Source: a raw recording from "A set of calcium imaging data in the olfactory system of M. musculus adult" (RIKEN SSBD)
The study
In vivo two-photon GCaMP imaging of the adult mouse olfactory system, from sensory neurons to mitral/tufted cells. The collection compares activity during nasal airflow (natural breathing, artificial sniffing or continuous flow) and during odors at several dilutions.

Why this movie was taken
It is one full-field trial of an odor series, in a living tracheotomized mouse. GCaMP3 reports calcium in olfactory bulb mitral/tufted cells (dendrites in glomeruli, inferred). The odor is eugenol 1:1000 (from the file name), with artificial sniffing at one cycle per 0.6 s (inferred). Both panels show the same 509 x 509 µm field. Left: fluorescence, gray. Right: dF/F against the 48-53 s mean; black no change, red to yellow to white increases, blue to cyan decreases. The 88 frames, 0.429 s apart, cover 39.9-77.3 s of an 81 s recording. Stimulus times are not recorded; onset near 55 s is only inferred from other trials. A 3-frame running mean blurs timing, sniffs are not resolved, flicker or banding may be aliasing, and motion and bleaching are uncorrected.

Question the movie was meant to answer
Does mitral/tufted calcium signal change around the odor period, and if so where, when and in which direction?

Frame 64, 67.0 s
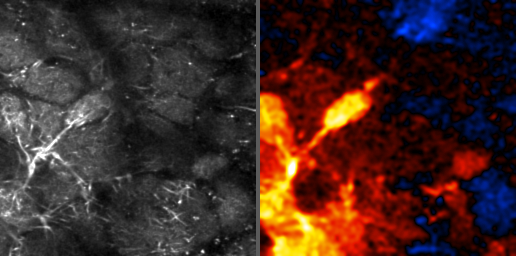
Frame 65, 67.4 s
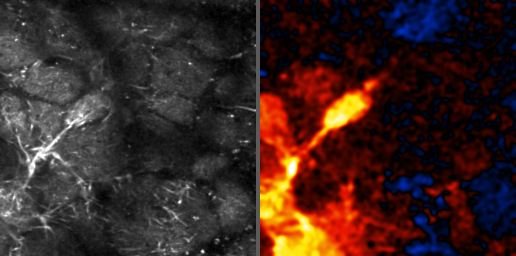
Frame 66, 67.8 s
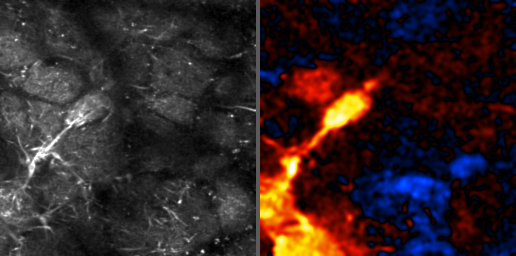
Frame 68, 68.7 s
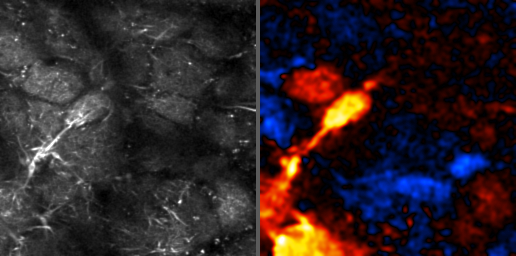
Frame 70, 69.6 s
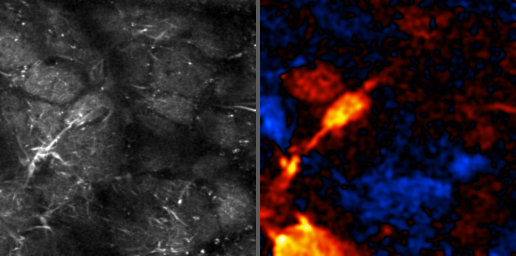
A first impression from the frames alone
A glomerulus that stays a hole in the odor map gains calcium as a unit when eugenol drive appears to end. Frames: at 55.8-58.8 s the oval stays near baseline while weaker excitation surrounds it. It creeps to only about 10% during the odor. From 67.4 s it rises across its full outline to about 25% by the notes, while the neighbouring edge territory collapses into a trough, and it then fades over several seconds. The notes report the same rise in two other trials. Established: off responses are known in bulbar juxtaglomerular neurons (PMC3578271). Inference: a whole mitral/tufted tuft acting as an off detector could be released from a neighbour's inhibition, could rebound intrinsically, or could have sensory neurons that eugenol blocks or that respond on washout.

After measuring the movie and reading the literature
A smell-map unit brightens when the odor ends
In 3 of 3 trials in one mouse, one unit of the smell map that barely reacts while eugenol appears to be on brightens by about a third for a few seconds just as its neighbours' responses collapse; after-odor responses of this kind are already known, and what causes this one was not tested.

What is missing comes first: odor length never varies, stimulus times are unrecorded, and no air-only trial or sensory-input recording is available. The cause is therefore untested, and a fixed delay after onset (11.9-12.1 s in 3 of 3 trials) cannot be excluded.

Each glomerulus pools dendrites of mitral and tufted cells serving one receptor. During eugenol most glomeruli at the left and bottom brighten, at least two darken, and one oval glomerulus looks like a hole. When the drive appears to end, that hole fills. The oval is up 5-8% early in the odor, ramps to about 13%, then reaches about 35% near 68.3 s and fades with a time constant near 4 s, in 3 of 3 trials with independent noise. The step is 7-13 times the spread of earlier steps and spans the glomerulus.

Processing does not explain it. Movement is under 0.15 pixel and the rise stops at the outline. Fine dendritic texture gains contrast about 1.6-fold while a silent glomerulus stays flat. Another baseline window gives the same rise. The three-frame mean blurs timing by about a frame but cannot create seconds of signal; the 81 s recording is cut to 39.9-77.3 s, which spans the event.

The interpretation needs trimming. The oval is not alone: 3 of 13 regions step up reliably, the others being two glomeruli suppressed during odor, and 70 of 1386 same-shaped positions step as much. Nor was it simply unaffected: against its flank it was 9-12% low at odor start in 3 of 3 trials, with texture agreeing weakly. That supports early suppression masked by neighbours' light. But the deficit is nearly gone by 60-63 s and reversed before offset, which speaks against simple release. The adjacent edge territory is not shown to be the inhibitor: fluctuations are uncorrelated and the oval's half-rise precedes the edge's half-fall in 2 of 3 trials, within frame resolution. 'Off detector' is wider than one glomerulus and one odor allow. Release or rebound in the bulb, sensory neurons recovering on washout, and a delayed response remain open.

The phenomenon is known. PMC13066794 images mouse mitral/tufted dendrites per glomerulus, with eugenol in the panel, and reports onset and offset populations with anticorrelated patterns. OFF responses are also known in juxtaglomerular neurons (PMC3578271) and mitral cells (PMC4219419). What remains is a modest control: artificial sniffing makes the offset sniff bursts described in awake mice (PMC3610170) an unlikely cause. The source paper and its figure S4 could not be checked.

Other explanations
1. Sensory-neuron origin (input suppressed or blocked by eugenol, recovering or rebounding on washout): about 30%. For: PMC8059884 reports M/T suppression is nearly always accompanied by glutamate suppression. Against: PMC13066794 argues sensory inhibition is unlikely to be the sole cause. Untested here.
2. Delayed excitation or a response to falling concentration: about 13%. For: slow ramp before offset, constant 12 s delay from onset. Against: the abrupt step coincides with neighbours' collapse. Untested.
3. Airflow or valve change at odor end: about 5%. Flow is not recorded; no similar step in this glomerulus at onset. Untested.
4. Motion, focus, haze, bleaching or processing: about 2%, contradicted by checks.
5. Offset sniff burst (the caution in PMC3610170, awake mice): about 1%, since the record states a tracheotomized animal and infers artificial sniffing.

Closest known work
Nearest: PMC13066794 (opened). Two-photon imaging of mouse M/T dendrites per glomerulus, 5 s odors including eugenol; distinct onset and offset populations, OFF anticorrelated with ON, rebound excitation after suppression discussed. Same: compartment, odor, phenomenon. Differs: GCaMP6f, awake, free sniffing; here tracheotomized, artificial sniffing (inferred), about 12 s apparent odor. Left as new: only the occurrence without free sniffing, in one glomerulus.
PMC3578271 (opened): juxtaglomerular OFF cells whose latency tracks odor duration; single cells, not an M/T tuft.
PMC4219419 (opened): mitral cells occasionally show off-responses; cells, not glomeruli.
PMC8059884 (opened): suppression shared by glutamate and M/T calcium; no offset-excitation passage found.
PMC3610170 (opened): apparent offset responses from sniff bursts in awake mice.
PMC7335155 (opened): antagonism in sensory neurons; no offset rebound found. PMC11908152, PMC4585128 (opened): no match for offset or rebound.

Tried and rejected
Drift, saturation, copied trials: none. Haze or focus: rejected by texture contrast with a flat control and an overtly suppressed positive control, 0.54-0.68. Baseline choice: changing it leaves the result. Uniqueness: rejected, 3 of 13 regions and 70 of 1386 positions. Reciprocity with the edge: not supported. Separating onset delay from offset by trial jitter: not possible, jitter about 0.2-0.4 s and delay constant. A movie with other conditions: not on the list. Detector offset not corrected.

